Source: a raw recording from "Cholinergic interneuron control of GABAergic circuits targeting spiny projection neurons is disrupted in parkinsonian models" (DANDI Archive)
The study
Cholinergic interneurons release acetylcholine in the striatum, where it acts on GABAergic interneurons that regulate spiny projection neurons. The authors ask how this circuit compares between healthy mice and Parkinson's disease models.

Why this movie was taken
It is one of many repeated trials imaging electrically evoked acetylcholine release in control and model mice. This one is a control male C57BL/6 mouse (mouse 1, slice 2, field 1, trial 2), in a live 280 µm sagittal slice. Two-photon imaging (920 nm) shows GRAB-ACh3.0, a membrane sensor that brightens on binding extracellular acetylcholine. Left: fluorescence, fixed linear contrast. Right: dF/F against the 3 s before the pulse, from -20% (black) to +150% (white). The field is a disc 50 µm across; black corners and central dot are unscanned, and fine flicker is photon noise. The clip runs 0 to 12.28 s, about 51 ms per frame; one pulse is logged at 4.95 s, from a bipolar electrode outside the field. Frames are smoothed over three in time and also in space, blurring fast onsets and fine detail; motion and bleaching are uncorrected. Raw frames after 241 of 276 are left out. Orientation is uncertain, no structures are labelled, and the caption names no drug.

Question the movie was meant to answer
Does the sensor signal change around a single electrical pulse, and if so when, where and for how long?

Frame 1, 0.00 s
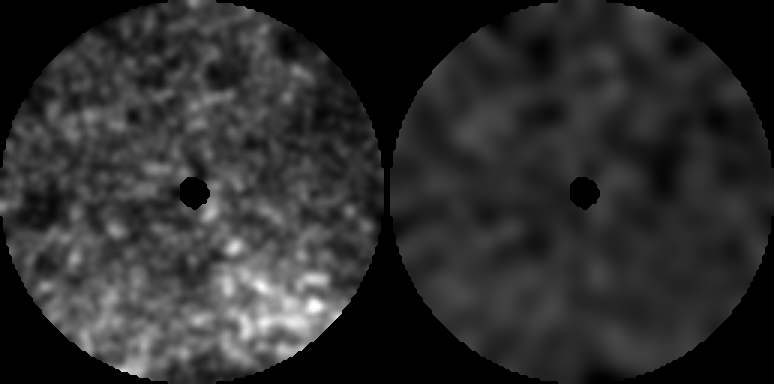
The striatal neuropil is at rest, about 5 s before the stimulus. Acetylcholine here comes mainly from cholinergic interneurons, which are only about 1-2% of striatal neurons but send dense, heavily branched axons through the tissue. From other work, these cells often fire spontaneously, even in slices. Acetylcholine released from their varicosities acts on nicotinic receptors, including those on GABAergic interneurons, and on muscarinic receptors, while acetylcholinesterase rapidly breaks it down and muscarinic autoreceptors restrain further release.

GRAB-ACh3.0, built on a muscarinic receptor, sits on cell membranes and reports acetylcholine reaching their outer face. It shows where transmitter arrives, not which axon released it. The pulse should excite cholinergic axons directly, along with other fibres, testing how much transmitter they release and how long it lasts.

Sensor fluorescence is uneven, strongest in one patch near the edge of the field, probably because sensor expression or membrane density is higher there; it need not mean more acetylcholine. Small dim gaps may be cell bodies or processes with little sensor. The dF/F map sits about 8% above its reference on average, with only the mottling expected from photon noise, so no local release event stands out. Some tonic acetylcholine could still be present, hidden within the baseline.

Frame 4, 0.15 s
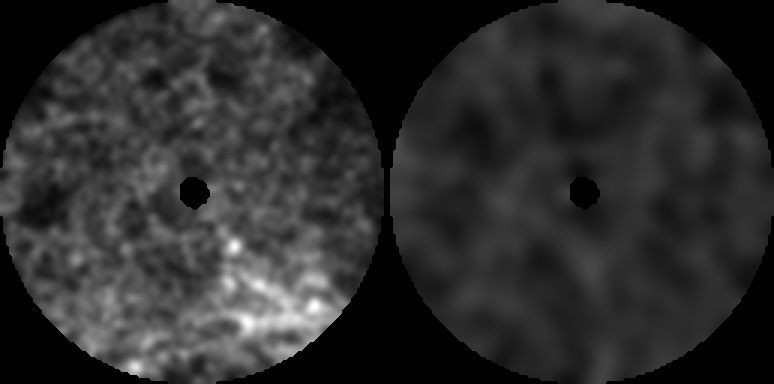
The striatal tissue stays at rest over these 150 ms, with no release event rising above the flicker. Faint lighter and darker patches in the dF/F map come and go in different places from one frame to the next, as photon noise would; acetylcholine released at a site should instead lift the sensor signal there and then let it decay over several frames.

The sensor-rich patch near the field edge keeps its place and its bright spots, and its dF/F is no higher than that of the neuropil around it. That supports reading it as a local difference in sensor-bearing membrane, although steady acetylcholine there would look the same. The dim gaps also persist, as expected of cell bodies or thick processes.

Any spontaneous interneuron firing now is probably too sparse, or its acetylcholine cleared too quickly by acetylcholinesterase, to show here. Small, brief releases could also be lost in the noise and smoothing, so this quiet does not prove that the cholinergic axons are silent.

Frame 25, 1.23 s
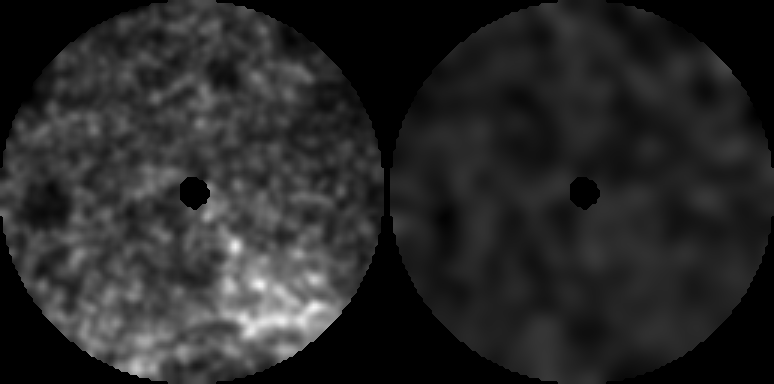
The striatal tissue shows no acetylcholine release event through this further second of rest. A faint lift beside the centre at about 0.5-0.6 s is gone by 0.72 s and covers only a small spot, so it is probably noise. The sensor-rich patch and the dim gaps also keep their places.

This longer quiet says a little more than before. In other slice recordings, cholinergic interneurons often fire at a few spikes per second, and their axons overlap heavily, so some spontaneous spikes could well have passed through this neuropil. If many axons had fired together, the sensor should have brightened broadly, and it did not. Scattered single spikes probably release too little acetylcholine, cleared too fast, to stand out.

The whole field does lose brightness, slipping from about 8% to 2% above the reference. The loss is smooth and is shared alike by the sensor-rich patch and the neuropil around it, which favours uncorrected bleaching, although a small fall in tonic acetylcholine cannot be excluded.

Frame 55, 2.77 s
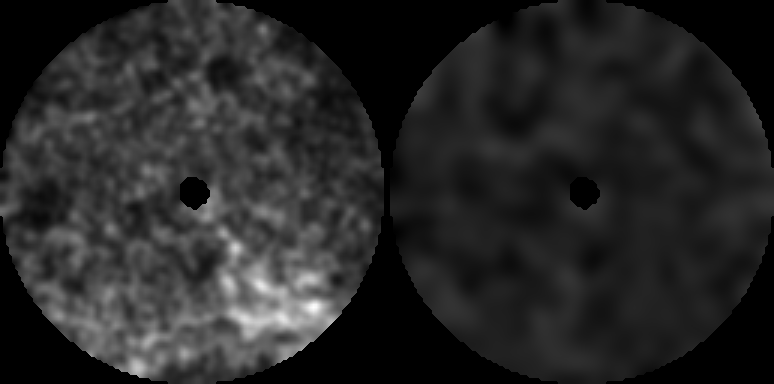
The striatal tissue remains at rest, and no acetylcholine release stands out. A faint lift at 2.52 s, between the centre and the field edge, is gone by 2.77 s, and a small dip beside the centre at 2.26 s is just as brief. Both are about as large as the flicker elsewhere, so neither counts as release or loss of transmitter. The field-wide dimming continues but has slowed to about 1-2% over this interval.

From about 1.95 s the recording is inside the 3 s used as the dF/F reference, so values near zero are partly built in, and steady tonic acetylcholine would be invisible. A synchronous burst of cholinergic axons should still rise above that average, and none does.

A strong release would be expected to leave the axons depressed for a while. With no large event here for almost 3 s, they are probably not depressed by recent synchronous activity, though ongoing single spikes could still keep some autoreceptor restraint in place.

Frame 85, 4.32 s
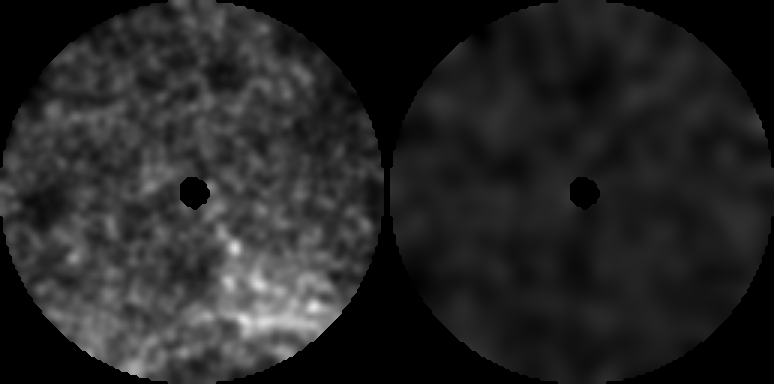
The striatal neuropil is still at rest about 0.6 s before the pulse, with no acetylcholine release standing out. A faint lift near the field edge at 4.06 s has faded by 4.32 s, and small dips at 3.80 and 4.06 s fall in different places. Transmitter release or a pause in firing shared by many cholinergic axons should change the sensor signal more broadly and for longer, so these are probably photon noise.

The sensor-rich patch and dim gaps keep their places, so the tissue has not shifted noticeably, and movement is unlikely to mimic release here. The field-wide dimming continues, but now at only 1-2% over 1.5 s, slower than at the start. A steady, slowing decline with no steps fits bleaching better than changes in acetylcholine release.

The axons therefore approach the pulse after more than 4 s without a detectable synchronous discharge. Their vesicle supply has probably not been drawn down by one, but this baseline cannot show how much tonic acetylcholine already occupies the sensor or the muscarinic autoreceptors.

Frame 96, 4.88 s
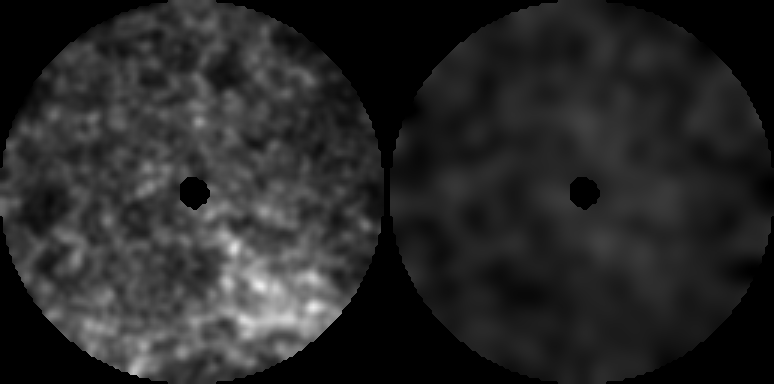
The striatal neuropil stays at rest until just before the pulse, with no clear acetylcholine release. A small lift beside the centre and a dip nearer the edge, both present at 4.52 s, linger to about 4.68 s and then fade. Temporal smoothing stretches such flicker, and neither spreads as a release shared by many axons should.

At 4.88 s the sensor is very slightly brighter over a broad area around and beside the centre, wider than the earlier flickers but no stronger. The label precedes the pulse by about 70 ms, yet the smoothing mixes in the following frame, during which the pulse falls. This could therefore be the first trace of evoked acetylcholine carried backward in time, or only noise; it is not evidence that axons released before the stimulus. If release has begun, the sensor should brighten strongly and widely in the next frames.

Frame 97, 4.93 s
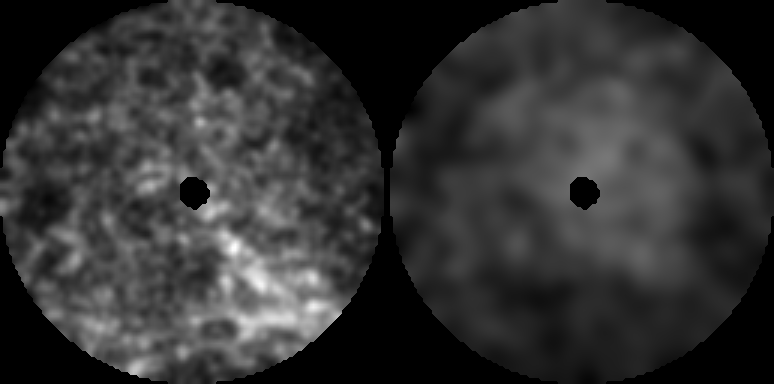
Acetylcholine is now reaching sensor-bearing membranes across much of the neuropil: GRAB-ACh3.0 brightens by about 35-40% around the centre and under 10% along most of the rim. This rise is broader and stronger than any earlier flicker, and it builds on the faint lift at 4.88 s, which now looks more like release blurred backward by the smoothing than noise. The label precedes the logged pulse by about 20 ms, but that blur includes later data, so the axons need not have fired early.

The pulse has probably excited many cholinergic axons at once, opening their calcium channels and releasing vesicles within milliseconds. Overlapping varicosities and short-range diffusion would explain a diffuse rise. The central emphasis may reflect local release, but could also arise if the centre was scanned after the pulse and the rim before it.

The sensor-rich patch is split. A narrow band running through it from near the centre toward the rim already brightens by about 25%, whereas the bright membrane beside it rises only a few percent. The band could be a sensor-bearing process, perhaps a dendrite, lying among active axons; abundant sensor alone clearly does not mark a strong response.

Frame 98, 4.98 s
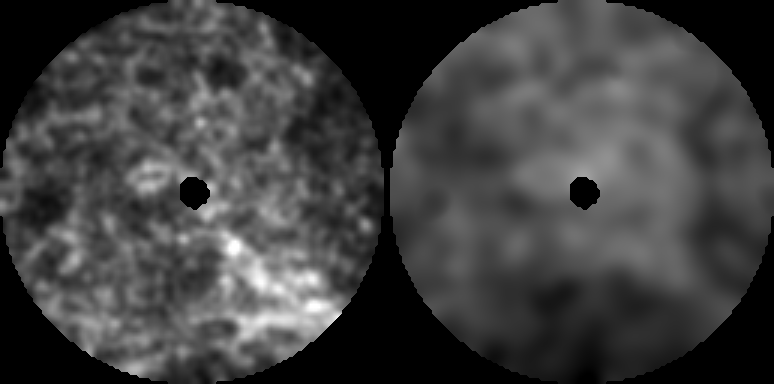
Acetylcholine is still building up around the sensor-bearing membranes. Over these 50 ms GRAB-ACh3.0 climbs to roughly 45-65% above baseline beside the centre, and the rise now reaches much of the rim. The axons' release is probably already over, since one spike empties vesicles within milliseconds; the continued climb more likely combines diffusion, sensor binding and temporal smoothing.

The rim catching up after the centre favours scan timing as part of the earlier central emphasis, and gives no sign of a wave crossing the tissue. One sector near the edge, bordering the sensor-rich patch, still barely responds. Scan order alone does not easily explain that, because other parts of the rim have risen, and the tissue shifts sideways by no more than about 0.1-0.2 µm, too little to hide a rise. The sector is at least as bright at rest as average neuropil, so sensor is present there; it may have fewer active varicosities nearby, or hold much of its sensor where acetylcholine cannot reach.

The band through the sensor-rich patch brightens further, to about 43%, while the rest of the patch stays below 10%. A small ring-shaped profile beside the centre also brightens, possibly membrane around a process, but its surroundings rise too, so it need not be a release site.

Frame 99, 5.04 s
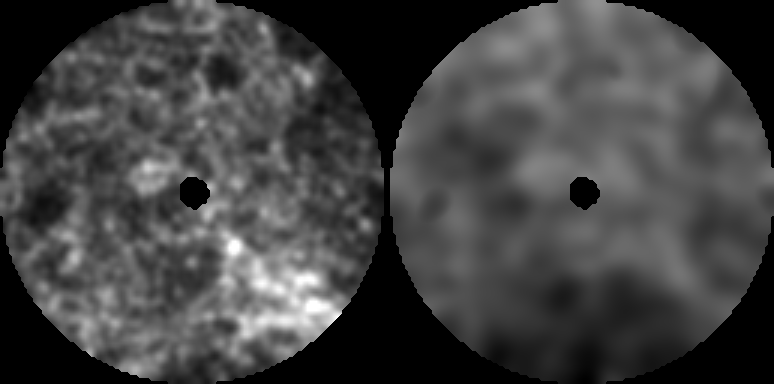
Acetylcholine's effect on the sensor is now at its peak for the field as a whole, about 90 ms after the pulse. GRAB-ACh3.0 averages about a third above baseline. Beside the centre it has already eased to roughly 40-57%, while the outer neuropil climbs from about a quarter to a third, making the response more even. This is the first smoothed frame built wholly from post-pulse data, so the rim's late gain is better explained by scan order and smoothing than by acetylcholine travelling outward.

With vesicle release probably finished, acetylcholinesterase and diffusion should already be lowering free transmitter. Sensor that still holds acetylcholine, and that unbinds more slowly, could keep the signal high.

The sector bordering the sensor-rich patch still stays within a few percent of baseline. Timing can no longer explain this, leaving fewer active varicosities or sensor that acetylcholine cannot reach. The patch itself remains split, with its narrow band near 48% and the rest near 9%, so neighbouring membranes a few micrometres apart report very different responses.

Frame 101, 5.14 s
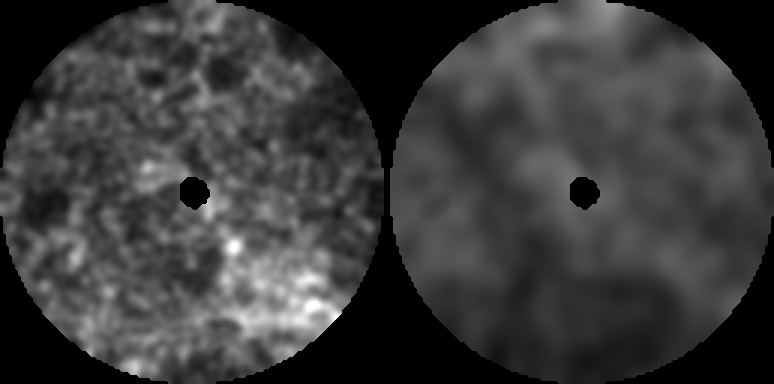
Acetylcholine is now being cleared from much of the neuropil, within 200 ms of the pulse. GRAB-ACh3.0 falls step by step through 5.09 s to roughly 15-35% above baseline across most of the responding area, averaging about 24%. The fall is broad, with no front crossing the tissue, as expected if acetylcholinesterase breaks down transmitter throughout the neuropil. Because the sensor must also unbind, free acetylcholine has probably dropped sooner and further than the signal.

The ring-shaped profile beside the centre and the rim opposite the weakly responding sector still stand out, but they started from higher peaks and have lost about the same fraction. They probably received more acetylcholine, or carry more responsive sensor, rather than clearing it more slowly.

The sector bordering the sensor-rich patch is now about 5-6% above its pre-pulse level, just above its own noise. Acetylcholine probably does reach it, but the response is several times smaller than elsewhere.

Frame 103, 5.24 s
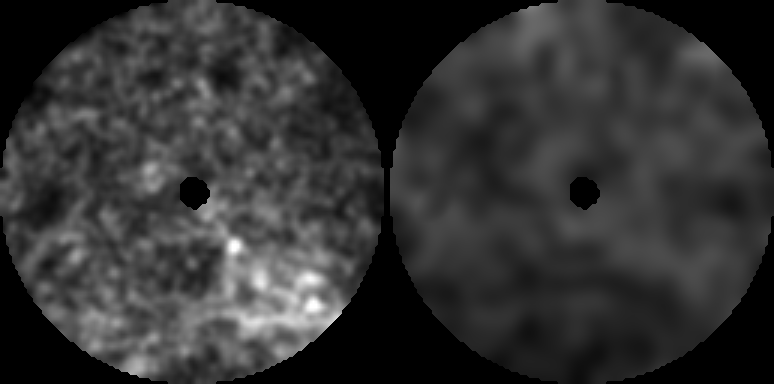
The neuropil is still clearing acetylcholine about 300 ms after the pulse, and no second release interrupts the fall. GRAB-ACh3.0 drops through 5.19 s to roughly 7-20% above baseline across most of the field, averaging about 15%. It has lost nearly as much as over the previous 100 ms, so clearance shows no sign of stalling. In other striatal slices, the same sensor's signal after electrical stimulation decays along one exponential curve, and inhibiting acetylcholinesterase prolongs it (PMC13449880), so the enzyme probably helps set the pace seen here, along with sensor unbinding.

The ring-shaped profile beside the centre has now largely faded into its surroundings, so it gives no good evidence of a special release or clearance site. The rim opposite the weakly responding sector still stays higher, in proportion to its larger peak. The band through the sensor-rich patch remains near 25%, having dropped from 48%.

The sector bordering the patch stays close to baseline and stands out less, mainly because the neuropil around it has dimmed. It shows no clear delayed response.

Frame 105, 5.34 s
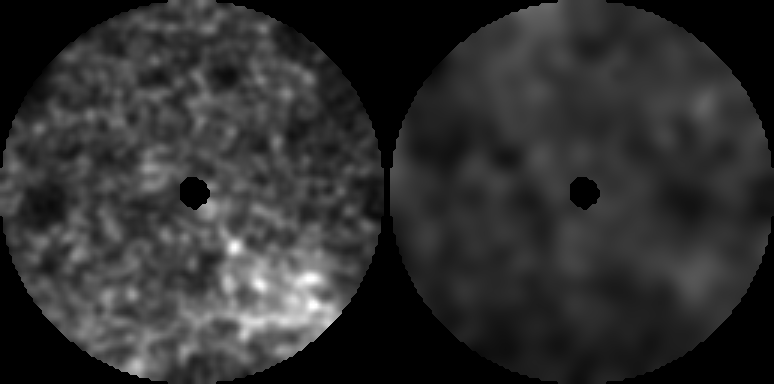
The neuropil is still clearing acetylcholine nearly 400 ms after the pulse: GRAB-ACh3.0 slips to roughly 3-17% above baseline across most of the field, averaging about 11%, with some areas already near zero. The fall is slower in absolute terms, but each 100 ms still removes roughly a third of what is left, so one clearance process with a time constant near 0.3 s is enough and no separate tail needs explaining. Nothing suggests renewed release from the axons.

One place departs from this. The narrow band through the sensor-rich patch has stopped falling, staying near 25% since 5.24 s while the field average drops to about 10%. Sideways movement is too small to account for it. Acetylcholine may be lingering around that process, through repeated or stronger local release or slower removal, or the sensor there may unbind more slowly; photon noise adds to the apparent pause.

The rim opposite the weakly responding sector stays somewhat higher, much as its larger peak predicts. Most other mottling changes place between frames, as noise would.

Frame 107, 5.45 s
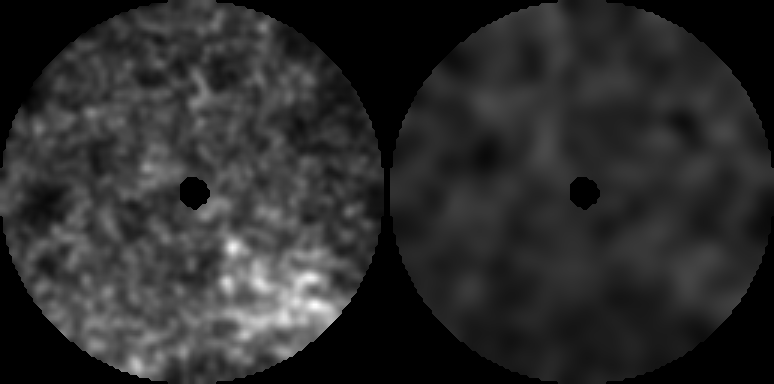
The neuropil has almost returned to its pre-pulse state about 500 ms after stimulation, with GRAB-ACh3.0 now averaging about 7% above baseline and between 1 and 12% across most of the field. The signal slips only about four percentage points over these 100 ms, but that is again roughly a third of what remained, so the decay keeps its earlier pace. Most of the released acetylcholine has probably been broken down. No broad second rise appears, so the axons show no sign of another synchronous discharge.

The rim opposite the weakly responding sector has dimmed towards its surroundings, as one shared decay predicts, and gives no case for slow clearance there. The band through the sensor-rich patch is falling again but still stands near 18%, about three times the field average, so its slower loss is now well separated from the rest. A small bright spot near another edge vanishes after 5.39 s, and a faint streak beside the centre is no stronger than the mottling. Smoothing can carry noise across neighbouring frames, so neither identifies a release site.

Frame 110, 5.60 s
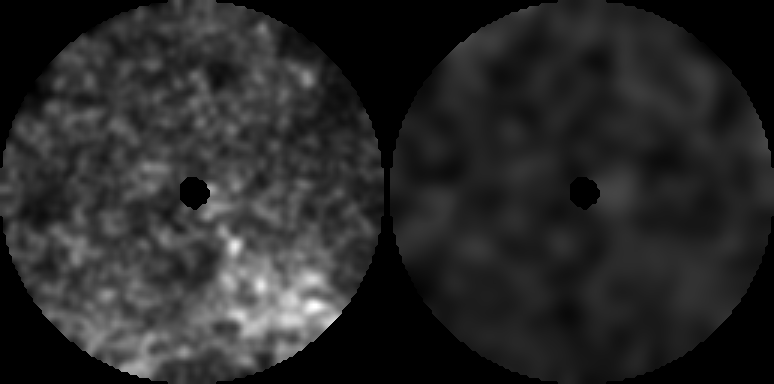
The neuropil has cleared nearly all of the evoked acetylcholine about 650 ms after the pulse. GRAB-ACh3.0 slips from about 7% to 2-3% above baseline on average, so any remaining signal is barely separable from photon noise across most of the field. The visible response there has therefore lasted little more than half a second, as expected if the axons released one brief packet and acetylcholinesterase kept it from lingering.

The narrow band through the sensor-rich patch is the exception: it is still roughly 12% above baseline, though the lift is now hard to pick out by eye. A small residue of acetylcholine or slowly unbinding sensor on that process could explain it. The streak beside the centre disappears by 5.55 s, and a new faint lift next to the centre at 5.60 s is no larger than earlier flicker.

The signal does not clearly fall below baseline. A pause in cholinergic firing or autoreceptor restraint could still follow the pulse, but tonic acetylcholine may be too low for its loss to show.

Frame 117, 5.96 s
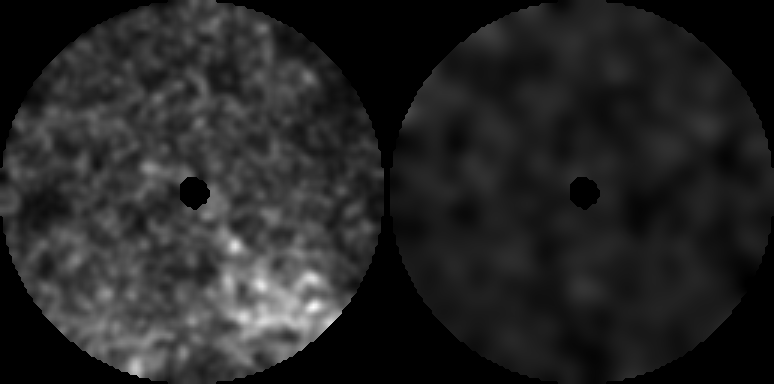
The neuropil is back at its pre-pulse level about 1 s after stimulation: GRAB-ACh3.0 slips the last few percent and, at 5.96 s, matches the value it had just before the pulse, 1-2% below the average reference. The band through the sensor-rich patch also fades to baseline by about 6 s, so even there the evoked acetylcholine leaves no lasting pool. No rebound suggests that the axons discharged together again.

The faint lift next to the centre lasts to about 5.75 s and is gone by 5.86 s. Another, near the rim away from the sensor-rich patch, lingers through 5.91 s and then weakens. Both outlast single-frame flicker, but remain small and local, so residual transmitter, a minor spontaneous release and smoothed noise cannot be told apart.

The slight dip below zero needs no pause in interneuron firing, because the field was already that low before the pulse from the slow dimming. A pause would have to push the sensor further down and then let it recover.

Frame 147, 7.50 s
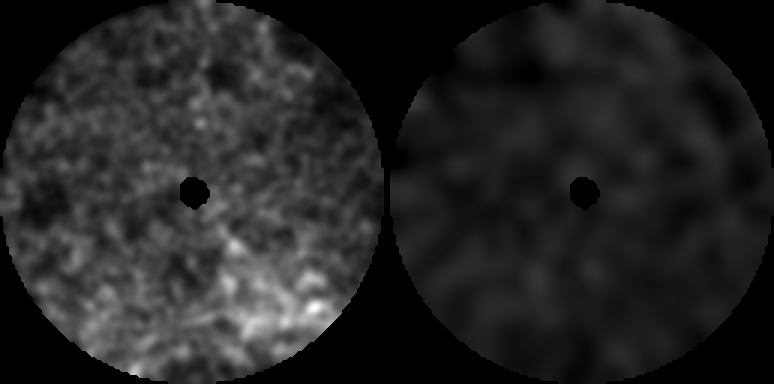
The neuropil stays at rest from about 1 to 2.5 s after the pulse, with no second acetylcholine release shared across the field, so the evoked response stays confined to the first second or so. The axons may be less able to release for a while after such a discharge, but only a second pulse could test that here.

GRAB-ACh3.0 drifts from about 2% to nearly 4% below its reference by 6.4-6.7 s and returns to about 2% below by 7.35 s, a swing of only one or two percent. Electrical stimulation can also release dopamine, which in other slices pauses cholinergic interneurons through D2 receptors (PMC6175576). Such a pause could lower tonic acetylcholine, but the areas that barely responded to the pulse dimmed at least as much as the strong responders, so a fall in acetylcholine is not the likely cause.

A faint lift at the rim away from the sensor-rich patch returns several times, strongest at 6.99 s. Repeated local release is possible, but noise at the dim field edge is at least as likely. A streak at 6.73 s is gone by 6.99 s.

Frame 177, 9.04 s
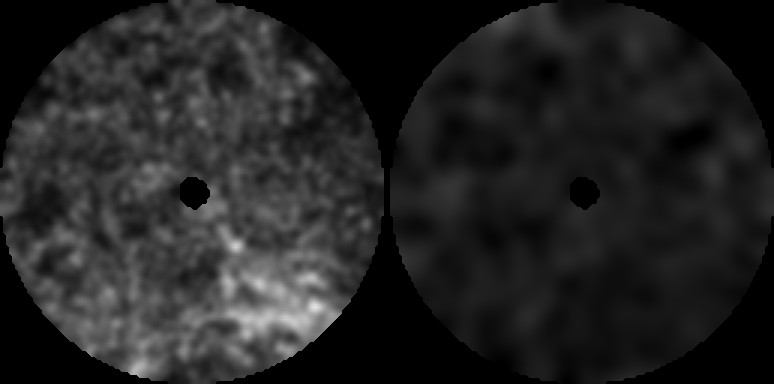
The striatal neuropil stays at rest from about 2.5 to 4 s after the pulse, with no further acetylcholine release shared across the field. GRAB-ACh3.0 sits about 3-4% below its reference. A faint elongated lift between the centre and the rim at 8.27 s is gone by 8.53 s, and small spots and dips elsewhere are just as brief, so none counts as release or a local loss of transmitter.

The slight darkening is real but does not recover 4 s after stimulation. In other slice work, pauses in cholinergic firing after a single evoked spike lasted about 0.6 s (PMC12187130), far shorter than this. The decline also continues the one seen before the pulse and appears equally in areas that barely responded, so slow bleaching is the likelier explanation. The sensor cannot show whether the interneurons have resumed single-spike firing, because such spikes were not resolved before the pulse either. The sensor-rich patch and the larger dim gaps keep their places, so the tissue has not shifted noticeably.

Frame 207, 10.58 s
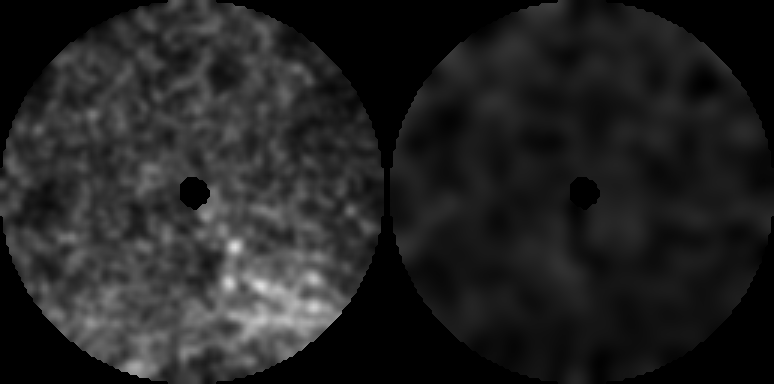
The striatal neuropil shows no acetylcholine release shared across the field from about 4 to 5.6 s after the pulse. A small lift between the centre and the rim at 9.81 s is gone by 10.07 s. A stronger one appears in the dim neuropil toward the rim at about 10.3 s, reaches roughly 35% over a few micrometres at 10.43 s, and is gone by 10.53 s. It is among the largest local lifts of the rest periods, so a small spontaneous release is possible, but noise is exaggerated where the sensor is dim, and one event cannot decide.

The quiet after the pulse now outlasts the 5 s of quiet before it. One pulse therefore set off no detectable later discharge shared by many cholinergic axons, and left no acetylcholine lingering at a level this sensor resolves. The darkening has deepened slightly, to 4-5% below the reference, and does not recover, which continues to favour slow bleaching over a firing pause. Whether the axons have regained their full capacity to release cannot be read from rest; that would take a second pulse.

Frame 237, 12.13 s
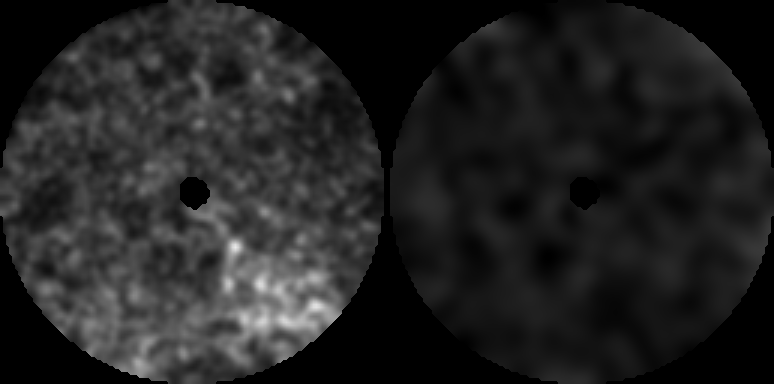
The striatal neuropil stays at rest through about 7 s after the pulse, with no further acetylcholine release shared across the field. GRAB-ACh3.0 now sits about 5% below its reference. A dip beside the centre at 10.84 s is gone by 11.10 s, a small lift at 11.61 s is gone by 11.87 s, and a faint lift at the rim at 12.13 s is no stronger than earlier flicker. The darkening still does not recover and is at least as deep in the areas that barely responded to the pulse, which fits slow bleaching better than a firing pause.

This trial therefore shows one broad acetylcholine signal, rising around the pulse, peaking within about 100 ms at a third above baseline on average, and fading within roughly 0.6-1 s along a single decay with a time constant near 0.3 s. Synchronous release from many cholinergic axons, then breakdown by acetylcholinesterase, probably explains it. The sensor's own kinetics and the smoothing shape that time course, and one trial without blockers cannot separate direct axon excitation from network-driven release.

